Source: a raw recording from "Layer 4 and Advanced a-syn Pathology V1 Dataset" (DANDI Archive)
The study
Alpha-synuclein preformed fibrils, which seed Lewy-like aggregates, were injected into mouse primary visual cortex (V1), and neuronal calcium was imaged there in living mice months later. This collection follows layer 4 activity (3-6 months) and, in another mouse line, advanced pathology.

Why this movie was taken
It is one of many routine runs, not chosen for what it shows, and may be uneventful. Live Scnn1a-Cre:GCaMP8s mouse 1269, V1, 6 months after injection; the file does not say whether it got fibrils or was a control. The run is labelled DG, read as drifting gratings; stimulus times are not stored. Two-photon imaging of GCaMP8s, mainly in layer 4 excitatory neurons; it brightens when they fire and does not label aggregates. Left: fluorescence, fixed contrast. Right: same field, dF/F above each pixel's 30th percentile, 0% black to +65% white; fine speckle is noise, embossed edges are tissue motion. Excerpt of raw frames 727-1326 of 1500 (10 Hz), 4 averaged per frame: 150 frames, 0.4 s apart, 0-59.6 s. Brief events are blurred. Frames rigidly aligned and smoothed; bleaching not corrected. No scale; orientation may be rotated or mirrored.

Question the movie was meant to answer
Which cells, if any, change in calcium signal during the run, when, and are any changes shared between cells?

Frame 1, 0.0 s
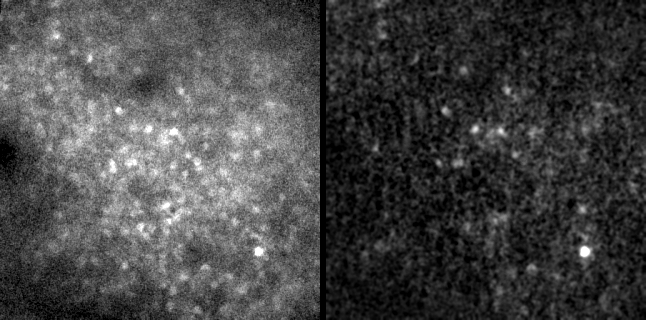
The tissue is mouse primary visual cortex, imaged where Scnn1a-Cre drives GCaMP8s mainly in layer 4 excitatory neurons. These cells receive thalamic visual input, excite one another locally and pass the signal chiefly to layer 2/3. When one fires, voltage-gated channels admit calcium, GCaMP8s binds it and brightens, then dims as calcium is pumped out. Many layer 4 cells prefer particular orientations, so gratings, if shown here, should recruit changing subsets. The run asks which neurons become active, when, and whether together; it cannot show aggregates or reveal whether this mouse received fibrils.

Activity is sparse at this moment. Small somata sit in a diffuse glow, probably neuropil plus out-of-focus cells, and dark patches at the edge and upper part of the field are probably blood vessels or their shadows. One neuron apart from the central group is strongly active, saturating the dF/F scale, so its calcium is well above its own baseline. A handful of central and upper cells, including two close neighbours, show weaker rises, while most of the labelled population stays near baseline. Several somata bright in raw fluorescence barely register in dF/F, so their brightness probably reflects indicator level or resting calcium. A single frame cannot tell whether the active cells share a drive or merely coincide.

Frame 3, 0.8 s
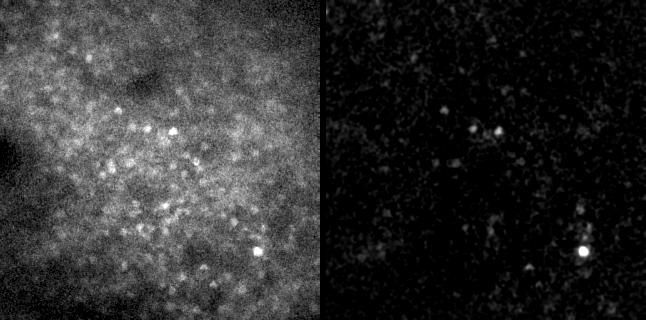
The labelled network's diffuse signal falls while a few neurons stay active. Between 0.4 and 0.8 s the glow between somata drops by about 9% of tissue fluorescence across the whole field, and dF/F there sinks toward zero. That glow pools calcium from dendrites, axons and out-of-focus cells, so the drop could mean that shared input, such as visual drive or an arousal-related signal, has just eased. The pattern of in-focus somata is the same on both sides of the drop, which argues against an axial shift of the brain; a field-wide change in collected light is harder to exclude from one step.

The strongly active neuron stays saturated throughout, which suggests continued firing or calcium not yet cleared, since GCaMP8s normally decays within about a second of a brief burst. Of the two central neighbours, one holds its signal as its surroundings dim, while the other falls from about 40% to 24%. Their activity therefore does not simply follow the shared background.

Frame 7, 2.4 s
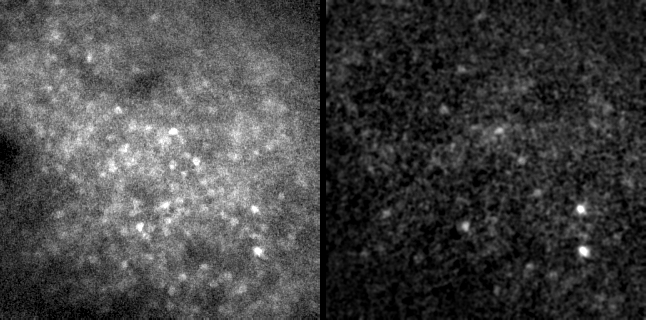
Several neurons are recruited in a loose sequence while the diffuse signal recovers. Between 0.8 and 1.2 s, a neuron near the persistently active cell, one in the central group and a weaker one between them brighten together. The first keeps climbing to saturation by about 1.6-2.0 s and stays high, suggesting sustained firing; the central one peaks at 1.2 s and then fades, as expected after a short burst. A lower central neuron joins from about 1.6 s. Of the earlier central pair, one is near baseline by 1.2 s and the other weakens but persists. Their near-shared onset but differing durations fit a common input reaching cells with different tuning or excitability, such as a grating, though chance overlap remains possible.

The neuropil glow rises gradually across the field from 1.2 to 2.4 s. This could be broad synaptic or arousal-related drive, but slow focal drift is not excluded. The original active neuron remains saturated, strengthening the case for repeated firing over slow clearance.

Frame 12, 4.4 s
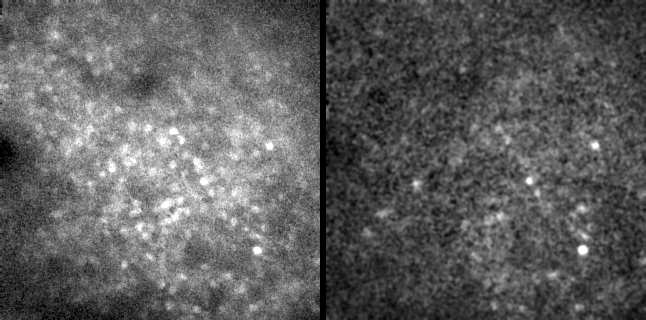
The active ensemble turns over: one set of neurons goes quiet as another switches on. The lower central neuron eases only slightly after its 2.4 s peak, holds until 3.6 s, then fades over the next second. The companion of the persistent neuron stays saturated until 3.6 s, then falls by 4.4 s, as expected when firing stops and calcium is cleared. Meanwhile a central neuron and one toward the field's edge begin rising at about 4.0 s and are bright by 4.4 s, joined by weaker cells, including one between the original pair. The original neuron stays saturated, so it spans both sets.

The diffuse signal dips until about 3.2 s, then climbs to its highest level of this interval as the new cells appear. Its reversal argues against one-way focal drift, and the in-focus somata keep the same pattern as it rises. A new grating recruiting differently tuned cells would explain this shared onset, but so could spontaneous or arousal-related input. The weaker, doublet-like rises sit on this bright glow, so they are less secure.

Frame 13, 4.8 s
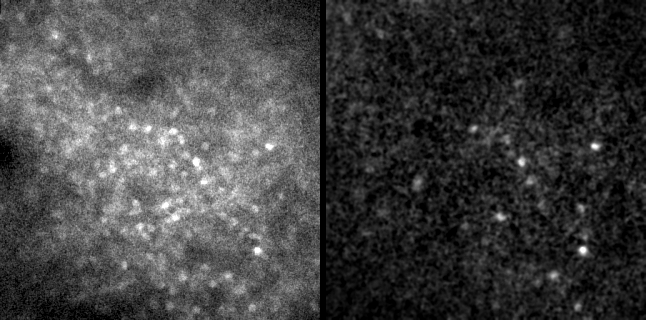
The local ensemble reshuffles as the diffuse signal collapses across the field. The central neuron that had just become bright falls from saturation to about half within 0.4 s, partly because the glow over it is lost, while its close neighbour, only modestly raised at 4.4 s, brightens strongly. An upper central cell also stands out from its surroundings, and a lower central one is clearer. The neuron toward the field's edge and the original persistent neuron stay bright, so the new set loses one member rather than ending together.

Cells rising while the neuropil drops argue for cell-specific firing rather than bleed-through from background, and the central cell's fall beyond the glow fits a brief burst now being cleared. This is the second abrupt, field-wide drop, about 4 s after the first. A recurring visual or arousal-related drive could space them so, but two drops do not establish a rhythm. The in-focus somata hold their pattern through the drop, so an axial movement is not needed to explain either the collapse or the neighbours' exchange.

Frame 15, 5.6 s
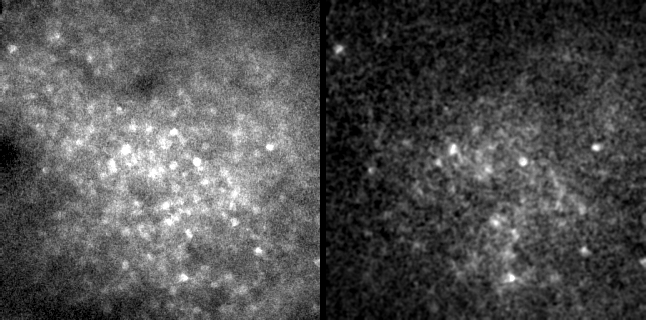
The network falls quiet, then recruits a largely new set of neurons. By 5.2 s most of the 4.8 s ensemble has dimmed, including the lower central cell, in keeping with bursts ending and calcium being cleared; one central neuron stays bright throughout. Both bright cells outside the central group also dim by 5.2 s, and their partial return at 5.6 s is no larger than the rise in the glow around them, so it does not show renewed firing.

Between 5.2 and 5.6 s, new somata light up together: one in the central group with weaker neighbours, one below the group, and others far out near opposite edges. The diffuse signal rises with them, most strongly through the central and lower labelled region, so it is probably partly calcium in dendrites and axons driven by the same input. A grating onset or arousal-related drive could recruit such scattered cells at once. The rest of the somatic pattern is unchanged, so cells moving into focus are an unlikely explanation; the thin bright streaks could be neurites or motion edges.

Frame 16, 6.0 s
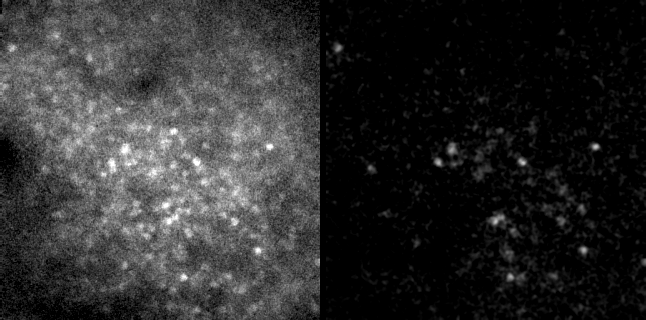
The ensemble recruited at 5.6 s largely outlasts the diffuse signal, which falls by about 15% of tissue fluorescence within 0.4 s, most steeply over the labelled centre. Most of its neurons, including the persistent central cell and those far from the group, stay above baseline but dimmer. Part of that dimming is loss of overlapping glow, and part may be calcium clearance after brief bursts. A cell next to the brightest new central soma and a pair in the lower central group lose less than their surroundings and so stand out, which suggests their own firing or calcium still to clear.

The streaks seen at 5.6 s fade, leaving a few weak soma-like spots, so they were not lasting structures. This third drop comes only 1.2 s after the second, weakening the idea of a 4 s rhythm. The in-focus somata keep their pattern through it, which speaks against axial movement; waning neuropil activity fits the steeper central loss, though a shift in collected light may contribute.

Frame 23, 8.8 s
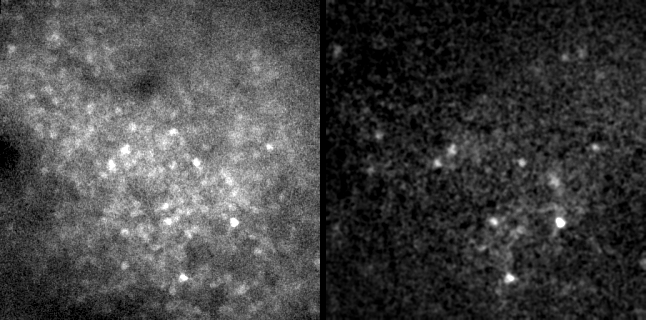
The network goes through a lull of about 2 s, then abruptly recruits a small set of neurons. From 6.4 to 6.8 s most somata and the neuropil sit near baseline, as expected when firing wanes and calcium is cleared. The outlying lower neuron remains active until about 7.2 s, then fades by 8.0 s; it is the cell that was saturated in the first 5 s. A central neuron stays active throughout, brightening by 8.0 s before weakening, so it probably fires on its own schedule.

The diffuse signal climbs from 7.2 to 8.4 s with few somata responding, possibly subthreshold or distributed input. Within the next 0.4 s, two lower neurons saturate, while another lower central cell and a close upper-central pair rise. Most were already above baseline at 6.0 s, so this is largely re-recruitment by a shared drive, perhaps a grating, although stimulus timing is unknown. The glow hardly changes then, which argues against a simple field-wide brightness artefact.

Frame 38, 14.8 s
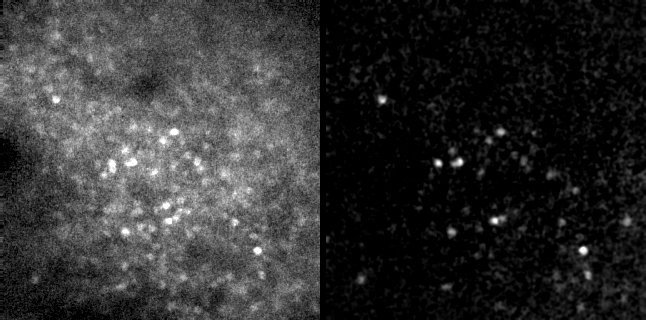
Activity passes through three partly overlapping groups of neurons. The two lower cells recruited at 8.8 s have different fates: one is weak by 10.8 s, while the other stays saturated to about 12 s, then declines to a weak signal by 14.8 s, fitting a longer firing episode followed by calcium clearance.

At 10.8 s the central group is nearly silent while several far-out neurons are bright, so drive reaches scattered cells rather than the local cluster. At 12.0 s two central cells, a neuron beside the group and one at the field's edge switch on within a single 0.4 s step. One lower central cell peaks only around 12.8 s. At 13.2 s the outlying lower neuron and an upper central one, both active in the first seconds, come back together; the upper central cell saturates by 13.6 s and has dimmed by 14.8 s, whereas two close central neighbours remain bright.

This staggered turnover fits differently tuned cells responding to successive gratings, or spontaneous activity. Between 13.6 and 14.8 s the diffuse signal collapses again, yet the outlying lower neuron and an upper one, on since 13.6 s, hold their signals, probably through their own firing. The somatic pattern is unchanged across the collapse, so a focus shift is unlikely to have caused it.

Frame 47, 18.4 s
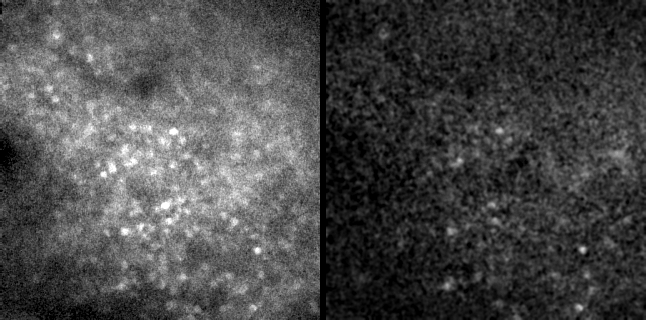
The active ensemble dissolves over about 3 s, its members dropping out at different times. By 15.2 s the upper central neuron and the right-hand member of the central pair have brightened to saturation, while its partner is already weakening. By 16.0 s both pair members and the lower central cell have faded, as expected once firing stops and calcium is cleared. The upper central and outlying lower neurons stay strong, then dim gradually through 18.4 s. That decline is slower than GCaMP8s usually decays after a brief burst, so their firing probably tapers rather than stops.

The diffuse signal peaks near 15.2 s, collapses by 16.8 s and recovers by 18.4 s, when few somata respond beyond a weak new cell near the lower edge. Glow and somatic activity therefore dissociate again, fitting subthreshold or distributed input in the neuropil. The in-focus somata keep their pattern as the glow changes, so axial movement is an unlikely cause. No new large ensemble is recruited here.

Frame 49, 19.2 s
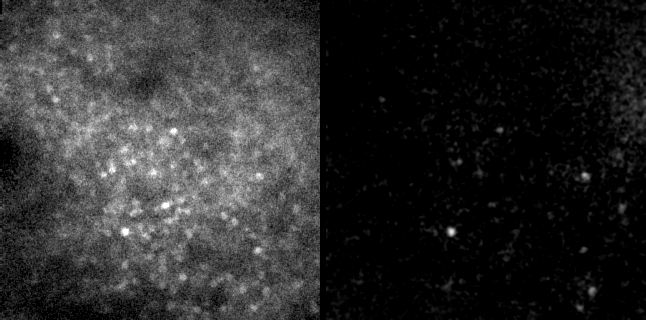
Two well-separated neurons switch on together just as the diffuse signal starts to fall. By 18.8 s a neuron at the lower margin of the central group, only weakly raised at 18.4 s, saturates, while one well outside the group brightens. Both remain active at 19.2 s; the outer one is dimmer, as the glow around it is also lost. Their common onset would suit similarly tuned cells receiving one input, but two cells in a single 0.4 s step could coincide by chance. The outlying lower neuron drops quickly over the same step and is weak by 19.2 s, so its long episode is ending.

The glow falls in two steps and nearly vanishes by 19.2 s, except for a patch near the upper edge on the outer neuron's side. Somata rising against this fall probably fire on their own account. The fall is only about half as deep over that patch as over the centre while the somatic pattern is unchanged, so locally persisting neuropil activity is a better explanation than tissue tilting through the focal plane.

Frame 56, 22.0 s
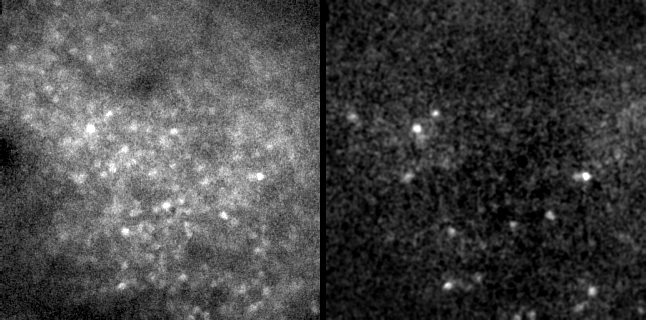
The two neurons that switched on together now part ways, and a new group is recruited. The neuron at the lower margin of the central group stays strong until 20.0 s, then dims to a moderate level by 21.2 s as firing wanes and calcium is cleared. The outer one climbs back to saturation and holds it through 22.0 s, and two weaker cells near the lower edge rise over the same seconds, so its drive may be shared beyond its first partner.

After a field-wide dip at 20.8 s, the diffuse signal recovers first on the side of the central group opposite the outer neuron. A blurred patch there at 21.2 s becomes a compact, saturated soma by 22.0 s, with dimmer neighbours that rise in the same steps. A lower-edge cell brightens by 21.6 s, and a cell between the group and the outer neuron by 22.0 s. Local neuropil input preceding somatic firing would fit, as would a new grating. The raw image is slightly soft at 21.6 s, so regained sharpness may exaggerate how abruptly the soma emerges, but it does not explain several cells rising together.

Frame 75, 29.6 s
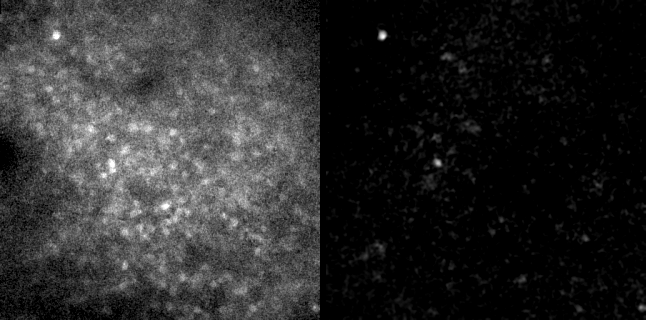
A broad group of neurons is recruited, then the network falls nearly silent with one neuron still strongly active. The outer neuron and the upper central one stay bright at 23.2 s. By 24.4 s the cell between the group and the outer neuron saturates, another lights up below it, and a trio appears far above them, so input probably reaches scattered cells together, as a grating could.

By 25.6 s most are fading, but the lower-edge cell and a neuron near the lower corner on the outer side jump together in one step, as they also did near 10 s, so this distant pair probably shares an input. The upper central soma remains visible in raw fluorescence as its dF/F falls, which favours firing over a focus shift for its earlier rise.

The diffuse signal drops at 24.8 s, stays low through 27.2 s, swells to one of its highest levels at 28.8 s and almost vanishes by 29.6 s. An isolated upper neuron, saturated by 28.4 s, stays bright through that loss, and a central cell brightens, fitting cell-specific firing. Waning network drive would explain the silence; the somatic pattern is unchanged, but this last fall is unusually uniform, so a change in collected light may add to it.

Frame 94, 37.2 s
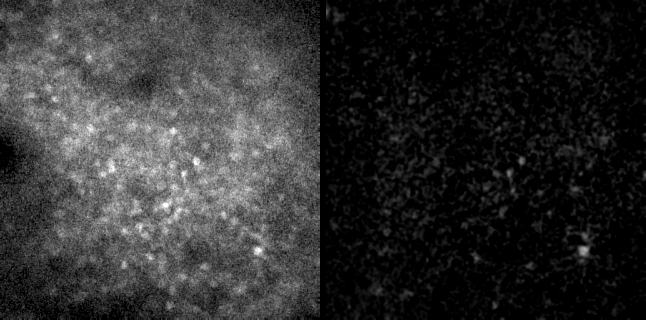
The network stays in a sparse state: single neurons take turns being active and no large ensemble forms. The isolated upper neuron remains saturated to 30.8 s, then fades to a moderate signal by 33.6 s, as expected when firing tapers and calcium is cleared. The central cell active at 29.6 s is already declining at 30.8 s, while a few scattered upper cells show modest rises that are gone by 33.6 s.

A different central neuron, the one active on and off through the first 15 s, switches on by 32.8 s, stays bright through 36.0 s and weakens by 37.2 s. The outlying lower neuron that was saturated at the start rises at 36.0 s and is stronger at 37.2 s. Both somata stay visible in raw fluorescence as their signals change, which favours firing over focus shifts. Their return after 15 s or more of quiet could reflect repeated visual preferences or independent spontaneous activity.

The diffuse signal is uneven at 33.6 s, broadens across the field by 34.8 s, then fades by 37.2 s without matching somatic recruitment. Weak distributed input would fit, as would slight tissue tilt, since the somatic pattern is less stable near 33.4 and 37.4 s. Thin streaks around the lower neuron could be neurites or motion edges.

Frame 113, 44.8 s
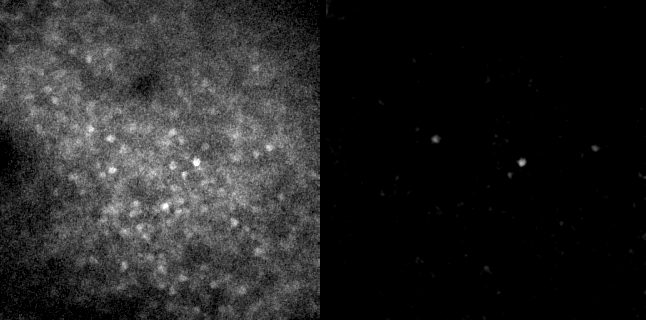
The network briefly leaves its sparse state, recruiting scattered neurons in two waves that each coincide with a swell of diffuse signal. By 38.4 s a lower central neuron saturates and another above it, to one side of the central group, brightens; at 38.8 s a neuron toward the field's edge on the outer side joins in, and the outlying lower neuron holds its signal to 38.8 s before fading. The first pair stays active at 39.6 s, joined by weaker cells near both upper corners, then dims sharply by 40.8 s as the glow collapses, fitting shared drive that ends and calcium being cleared.

The glow rises again at 42.0 s, most visibly on the outer side by 42.4 s, where the same edge neuron lights up for a second time, then strengthens across the field by 43.6 s. It is gone by 44.8 s, yet a central neuron stays at its strongest level of the interval. A cell close to the earlier upper one rises at 44.0-44.4 s and is still visible, though fading, at 44.8 s. Both outlast the shared background, which favours their own firing. Successive gratings or spontaneous waves of input could explain the turnover.

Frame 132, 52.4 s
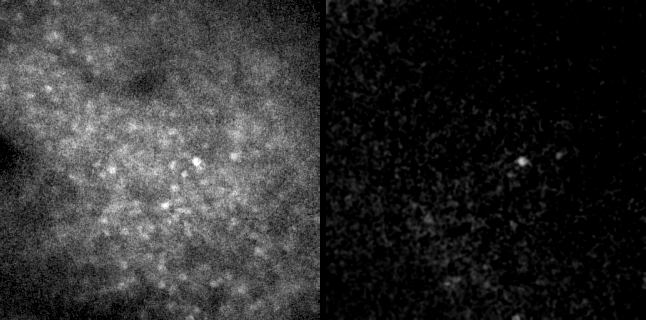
One central neuron dominates the interval, staying above baseline in every frame, while other cells join only briefly. The two other cells raised at 44.8 s fade by 46.0 s. As the diffuse signal swells at 47.2 s, two close neurons far below the group and one near the edge on the side opposite the outer neuron light up together, then weaken by 48.8 s and nearly vanish by 50.0 s, fitting a short shared drive followed by calcium clearance. The lower pair returns weakly with the next swell, at 51.2 s.

The central neuron follows its own course. It peaks at 45.6 s, falls before the first swell begins and recovers to a strong plateau at 49.6-50.4 s, when the glow is gone. It dips again at 51.2-51.6 s, during the second swell, and returns to its highest level at 52.0 s. One dip starting ahead of the glow makes inhibition recruited by broad input unnecessary; pauses between bursts would do. The second swell moves from one side of the field to the other by 52.4 s, when many raw somata are slightly blurred, so tissue tilt or movement is a real alternative to travelling neuropil activity.

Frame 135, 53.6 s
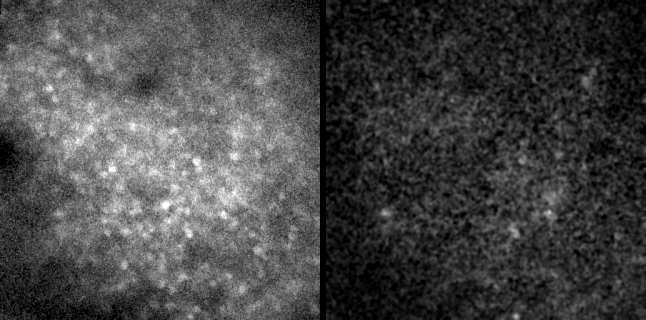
The long-active central neuron winds down as a lower central neuron takes over, and then the diffuse signal returns across the field. The first cell weakens progressively from 52.4 s and is only slightly above the glow by 53.6 s, while its soma stays visible in raw fluorescence, so its firing is probably tapering. The lower cell brightens at 52.8 s, when the neuropil is almost silent, which favours its own firing; its two-lobed outline by 53.6 s is probably a close neighbour joining, though brain motion could mimic that.

Between 53.2 and 53.6 s the glow jumps by about 14% of tissue fluorescence, together with modest rises in a cell and hazy patch on the group's outer flank, one far to the opposite side, and a faint upper pair. A grating or arousal-related drive could recruit these scattered cells. Sparsely labelled tissue brightens almost as much as the centre, so a change in collected light may contribute to the glow, but the somata rise above it.

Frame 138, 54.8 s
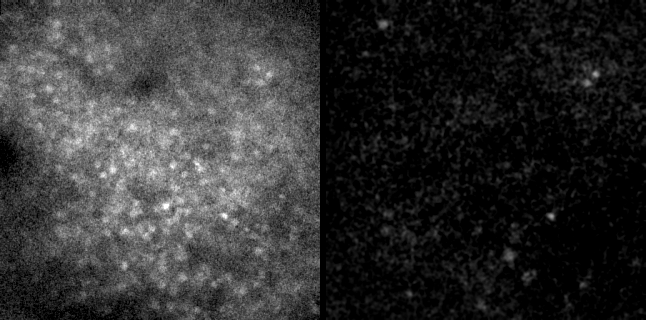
The broad input fades over about a second, leaving activity in a few scattered neurons. The diffuse signal steps down from 53.6 s and is nearly gone by 54.8 s, while the faint upper pair brightens into two distinct somata by 54.0 s, stays strong at 54.4 s, then weakens. A neuron near the opposite upper corner rises in the same step and peaks at 54.4 s. The flank neuron peaks at 54.0 s and persists, dimmer, as the haze beside it disappears, so its signal is not just surrounding neuropil. The lower central cell and the one far to the opposite side fade, fitting short bursts followed by calcium clearance.

Two lower neurons show modest rises late, at 54.4 and 54.8 s, so recruitment is staggered. A shared drive, such as a grating, reaching differently tuned cells would fit. Raw sharpness across the rest of the field does not improve beyond its usual range as the upper pair appears, so refocusing is an unlikely cause of its onset, and its later dimming while still sharp favours a real calcium decline.

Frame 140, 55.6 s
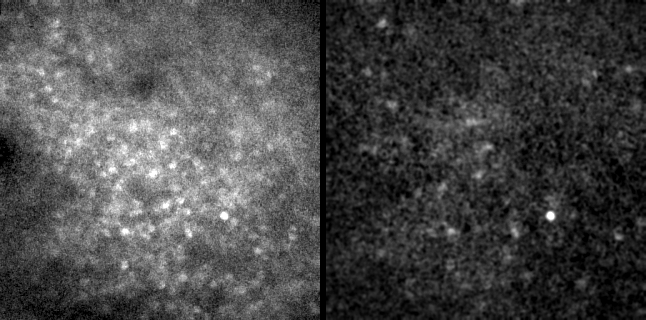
The flank neuron that outlasted the previous broad input now fires much harder, while most of its earlier companions quieten. Its dF/F, modest at 54.8 s, climbs through 55.2 s to saturation by 55.6 s, when its soma is also among the brightest in raw fluorescence. Calcium left from its 54.0 s peak should only be falling, so this rise probably means renewed firing that adds calcium faster than it is cleared. The upper pair fades almost to background and the two late lower neurons weaken, as expected after short bursts, while the neuron near the opposite upper corner stays weakly active.

The diffuse signal recovers across the field to about its 53.6 s level, and several central and lower somata rise by 55.6 s, one at the lower margin of the central group clearly above the glow. A shared input could drive both. The overall somatic pattern stays within its usual sharpness, so refocusing is not needed, although the streak on one central rise may be motion.

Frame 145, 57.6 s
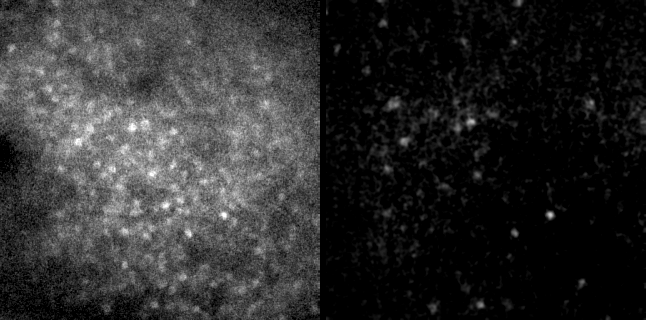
The flank neuron's burst ends as a new set of neurons is recruited on the opposite, upper flank of the central group. The flank cell stays saturated to 56.4 s, then dims steadily, as expected when firing eases and calcium is cleared. Its lower neighbour rises to a peak around 56.4-56.8 s and fades with it, so their activity overlaps despite different onsets.

At 56.8 s two somata on the upper flank brighten together within a band of raised diffuse signal, while the lower outer side of the field stays dark. Such local neuropil and somatic activity suggests input shared by that patch, perhaps a grating. By 57.2 s the band thins and scattered distant cells appear, some newly distinct in raw fluorescence, so refocusing may contribute to these.

The glow then collapses almost field-wide by 57.6 s, leaving several of these somata dimmer but above baseline. Waning input would fit, and the somatic pattern shows no matching change, so axial movement is an unlikely cause of so abrupt a loss.

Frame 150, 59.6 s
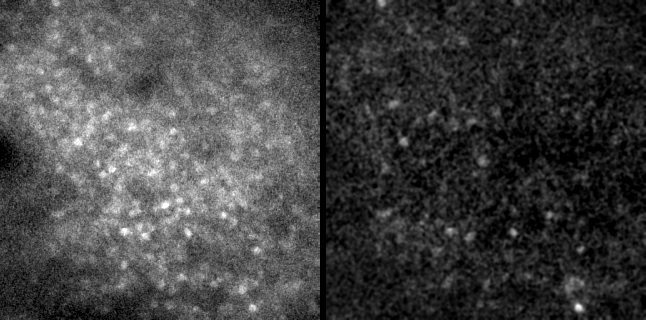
One neuron near the lower corner on the outer side takes over as the flank neuron's burst finishes winding down. The flank cell dims from 58.0 s to a weak signal, as expected when firing tapers and calcium is cleared. Its lower neighbour weakens at 58.8 s but recovers by 59.6 s, so it may be firing again. The corner neuron appears at 58.4 s, dips, then strengthens to become the strongest signal at 59.6 s. It is the same cell that was active near 10-13 and 25-28 s, and other somata keep their pattern as it appears, so this is real calcium entry rather than a cell moving into focus. The two upper-flank neurons persist at modest levels, and a central cell joins from 58.4 s.

The diffuse signal rises at 58.4 s, falls at 58.8 s and returns by 59.2-59.6 s. These quick reversals leave the in-focus somata unchanged, so they fit neuropil calcium or collected light better than axial movement. Across the excerpt, groups of cells switch on within one step more often than independent timing would give, but no grating response can be assigned without stimulus times.

